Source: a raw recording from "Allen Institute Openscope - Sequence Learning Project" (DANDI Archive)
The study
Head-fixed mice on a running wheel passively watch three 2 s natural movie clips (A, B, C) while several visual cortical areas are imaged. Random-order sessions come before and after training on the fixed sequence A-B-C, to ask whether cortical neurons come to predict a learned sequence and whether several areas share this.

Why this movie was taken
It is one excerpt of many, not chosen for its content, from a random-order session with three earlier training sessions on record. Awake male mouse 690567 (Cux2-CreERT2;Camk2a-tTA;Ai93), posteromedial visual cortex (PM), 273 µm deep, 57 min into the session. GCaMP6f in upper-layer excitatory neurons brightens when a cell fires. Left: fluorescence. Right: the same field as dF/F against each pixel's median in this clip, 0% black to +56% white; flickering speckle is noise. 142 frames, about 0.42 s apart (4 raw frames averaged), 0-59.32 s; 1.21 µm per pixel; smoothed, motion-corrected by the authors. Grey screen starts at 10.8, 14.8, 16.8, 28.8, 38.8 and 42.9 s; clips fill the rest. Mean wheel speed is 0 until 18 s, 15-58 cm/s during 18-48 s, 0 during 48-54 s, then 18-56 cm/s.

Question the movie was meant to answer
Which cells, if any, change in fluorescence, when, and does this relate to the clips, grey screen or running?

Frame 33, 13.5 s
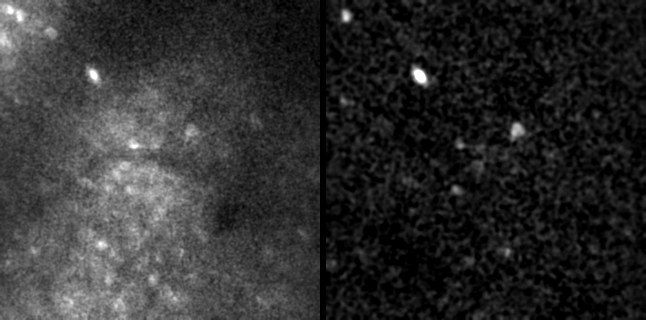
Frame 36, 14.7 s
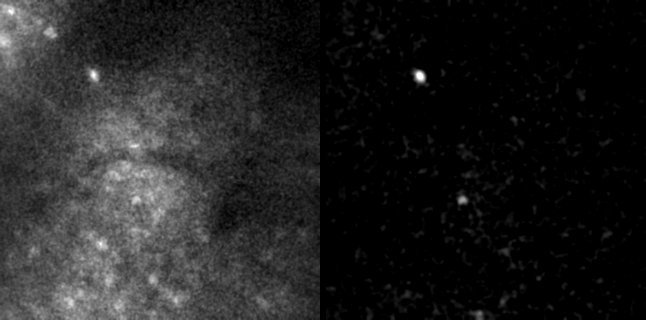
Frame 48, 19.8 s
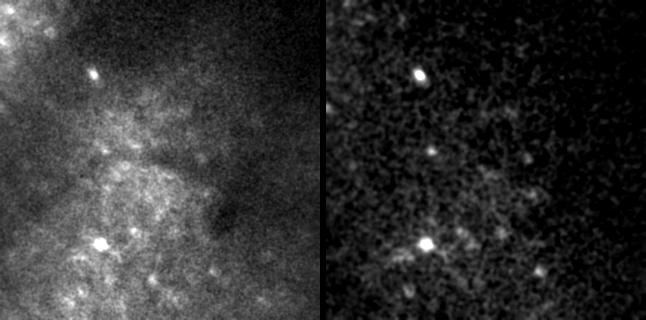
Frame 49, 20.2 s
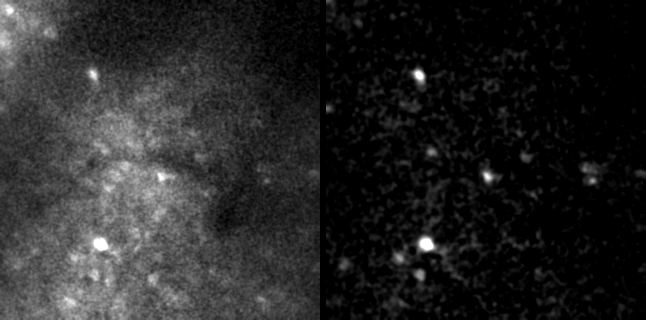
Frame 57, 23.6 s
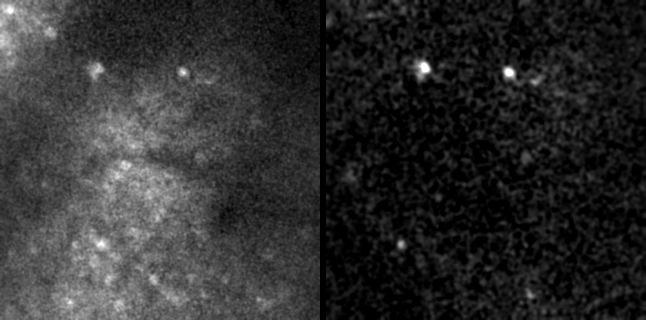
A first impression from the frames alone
The clip B candidate neuron may respond to B mainly while the mouse runs. Seen: this neuron has clear events at 23.6-24.0, 25.7, 45.9 (weak) and 57.6-58.1 s. A faint spot at the same place at 10.1 s is probably the fifth event counted in the summary. All fall about 0.7-1.3 s into clip B. From the clip times in the notes, B starts at 0.8, 2.8, 6.8, 8.8, 12.8, 48.9 and 52.9 s at rest, and at 20.8, 22.8, 24.8, 44.9 and 56.9 s during running. The cell therefore responds in 4 of 5 running showings and 1 of 7 resting ones, and the resting event is faint. An exact one-sided test gives about 0.045, uncorrected and on a cell chosen afterwards, so this is only a lead. Inference: running may gain-modulate or gate a clip-locked input in single PM cells even though the average number of active cells does not follow running. A competing pattern is that 3 of the 5 responses come when B follows another B.

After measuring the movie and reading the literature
A neuron's clip response is larger during running
In one minute of recording, one cell in mouse visual cortex answered the same moment of one film clip in 4 of 5 showings while the mouse ran and clearly in only 1 of 7 at rest, which fits the known effect of running or arousal on visual cells but cannot be told from slow drift or from clip repetition.

First, what is missing. Whether running causes the difference needs the whole session, with many running bouts, matched preceding clips, and pupil and gaze. None is in this one-minute excerpt. The one test here that respects the running blocks does not reach 0.05 (p = 0.083, its minimum).

What is seen: a small neuron in PM brightens about 0.8-1.3 s into clip B and is close to silent for A, C and grey (B versus non-B p = 0.0005; 0 of 18 non-B events above z 3). It ranks first of 86 spots for B preference. It answers 4 of 5 running Bs and 1 of 7 resting Bs, exact p = 0.045, which fails at a looser or stricter cut-off. Mean responses are about 25% dF/F running and 3% at rest, for any ROI size, neuropil weight or time window tried. Motion and focus do not explain it. Averaging and display cannot create a state difference, but excerpting leaves one long running block plus a tail.

"Mainly while running" should be read as gain, not gating. The resting event at 9.7-10.1 s peaks at 23%, above one of the four running events, and a smaller rest bump occurs at 7.2-8.0 s. The same field eight days earlier registers with a correlation of 0.87 around the cell. There the B preference is weak but present (p = 0.007; 1.2% of random pixels do as well), including B responses with the wheel still. Responses touching running are larger (10.2 versus 4.1%, four trials each, p = 0.086), a post hoc hint.

Against running: the first running B gave nothing. A preceding B also predicts large responses, and each factor survives stratifying by the other, though the earlier movie does not support repetition alone. Across the field running raises B responses in 10 spots and lowers them in 16. Among the six B-preferring spots, four are larger in running and two lean the other way; rotations give 0-1, p = 1/12. Seven distant spots share this cell's pattern, but a rotation gives eight, so I withdraw that as evidence.

I put 50% on a real running or arousal gain on this one cell, 30% on drift or chance, 15% on repetition alone, about 5% on artefact. No claim is made for PM cells in general.

No source paper was found. The nearest known work, PMC8967903, already shows mixed running tuning of single cells in areas including PM and higher reliability during running; PMC9481246 shows that movie representations vary with behavioural state. What is left is one example.

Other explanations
1. Stimulus history (B after B): mean 25.8% in 4 trials after B versus 6.0% in 8 others, permutation p = 0.028; within running strata p is about 0.01-0.02. For: the two biggest events are the 2nd and 3rd of three Bs, and the best rest event also follows a B. Against: 56.9 s follows C and is 30%; as a yes/no count it is 3/4 versus 2/8, p = 0.15; in the earlier movie the 2 B-after-B trials (8.8%, 5.2%) are not larger than 16.8 or 34.8 s, which follow A (11.3%, 16.4%). About 15% as sole cause; it may add to running.
2. Slow excitability drift or chance clustering in a sparse unreliable cell: about 30%. For: rotation p = 0.083, a cell picked afterwards, and the co-fluctuation result failing rotation. Against: the response returns at 56.9 s when running resumes, after two silent resting Bs.
3. Gaze or pupil differences between states: untestable, no eye data in the movie. Part of the 50% may be this.
4. Focus or lateral shift with running: under 5%. Shifts at most 0.3 px, local images match, non-B baseline unchanged.
5. Bleed-through from nearby cells or neuropil: under 5%. A compact spot at constant position, independent of neuropil weight. A neighbour at (72, 258) is active at 45.4-46.3 s, so the weak 44.9 s trial is the least safe; without it the running count is 3 of 4.
6. Averaging, display or excerpting: 4-frame averaging lowers and blurs events equally in both states and cannot create a state difference; smoothing cannot create B-locking. Excerpting can matter: one minute of a much longer session supplies one long running block plus a tail, which is exactly why rival 2 stands.

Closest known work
Nearest: PMC8967903 (opened, passages read). Allen two-photon data in six areas including PM, natural movies included. Same: neurons in all areas have diverse running tuning, positive and negative; single-neuron reliability rises with running although activity in PM often falls. Differs: population statistics, reliability measured on gratings, not one cell's clip-locked event. What is left as new is only a single-cell example for one moment of a clip.
PMC9481246 (opened, passages read): behavioural state changes similarity between repeats of the same natural movie across visual areas. Differs: population vectors, Neuropixels.
PMC8397750 (opened, passages read): V1 cells show sparse episodes, stable in movie time and variable in gain across weeks. Same: a B-locked episode, weaker 8 days earlier. Differs: V1; behaviour was not the tested cause.
PMC8873261 (abstract only): V1 pyramidal cells depress or sensitize with stimulus history and locomotion increases gain. Relevant to the B-after-B rival.
PMC9512619 (abstract only): fidgets are broadcast across visual areas without modulating visual responses. Differs: fidgets, not running.

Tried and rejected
- Lateral motion, focus shift, baseline change: rejected as causes.
- ROI radius, neuropil weight and time window: no consequence.
- Running raising B responses across the field: not seen, 10 spots up and 16 down of 86; active spots per frame 3.6 at rest, 3.5 running.
- Shared trial pattern with distant spots as evidence of an ensemble: withdrawn, fails rotation (p = 0.17).
- Wheel speed within the 5 running Bs: rho 0.82, p = 0.09, not used.
- LM movie, same mouse: more active spots when running (3.0 versus 0.5 per frame); 1 of 61 spots is both B-preferring (p < 0.01) and larger in running. Another area and plane.
- Earlier PM movie: 0 of 124 spots meet both criteria for B, but with 1 trial classed as running in that screen none could; for C, 3 of 124 do.
- Main movie: 0 spots meet both criteria for A or C.
- A first reading that the earlier B responses came "at rest" was dropped: 2 of the largest (16.8, 34.8 s) touch running bins, only 3 s wide.
- A check failed partway on a missing-value error; its motion figures were printed first and the screen was rerun as a check.

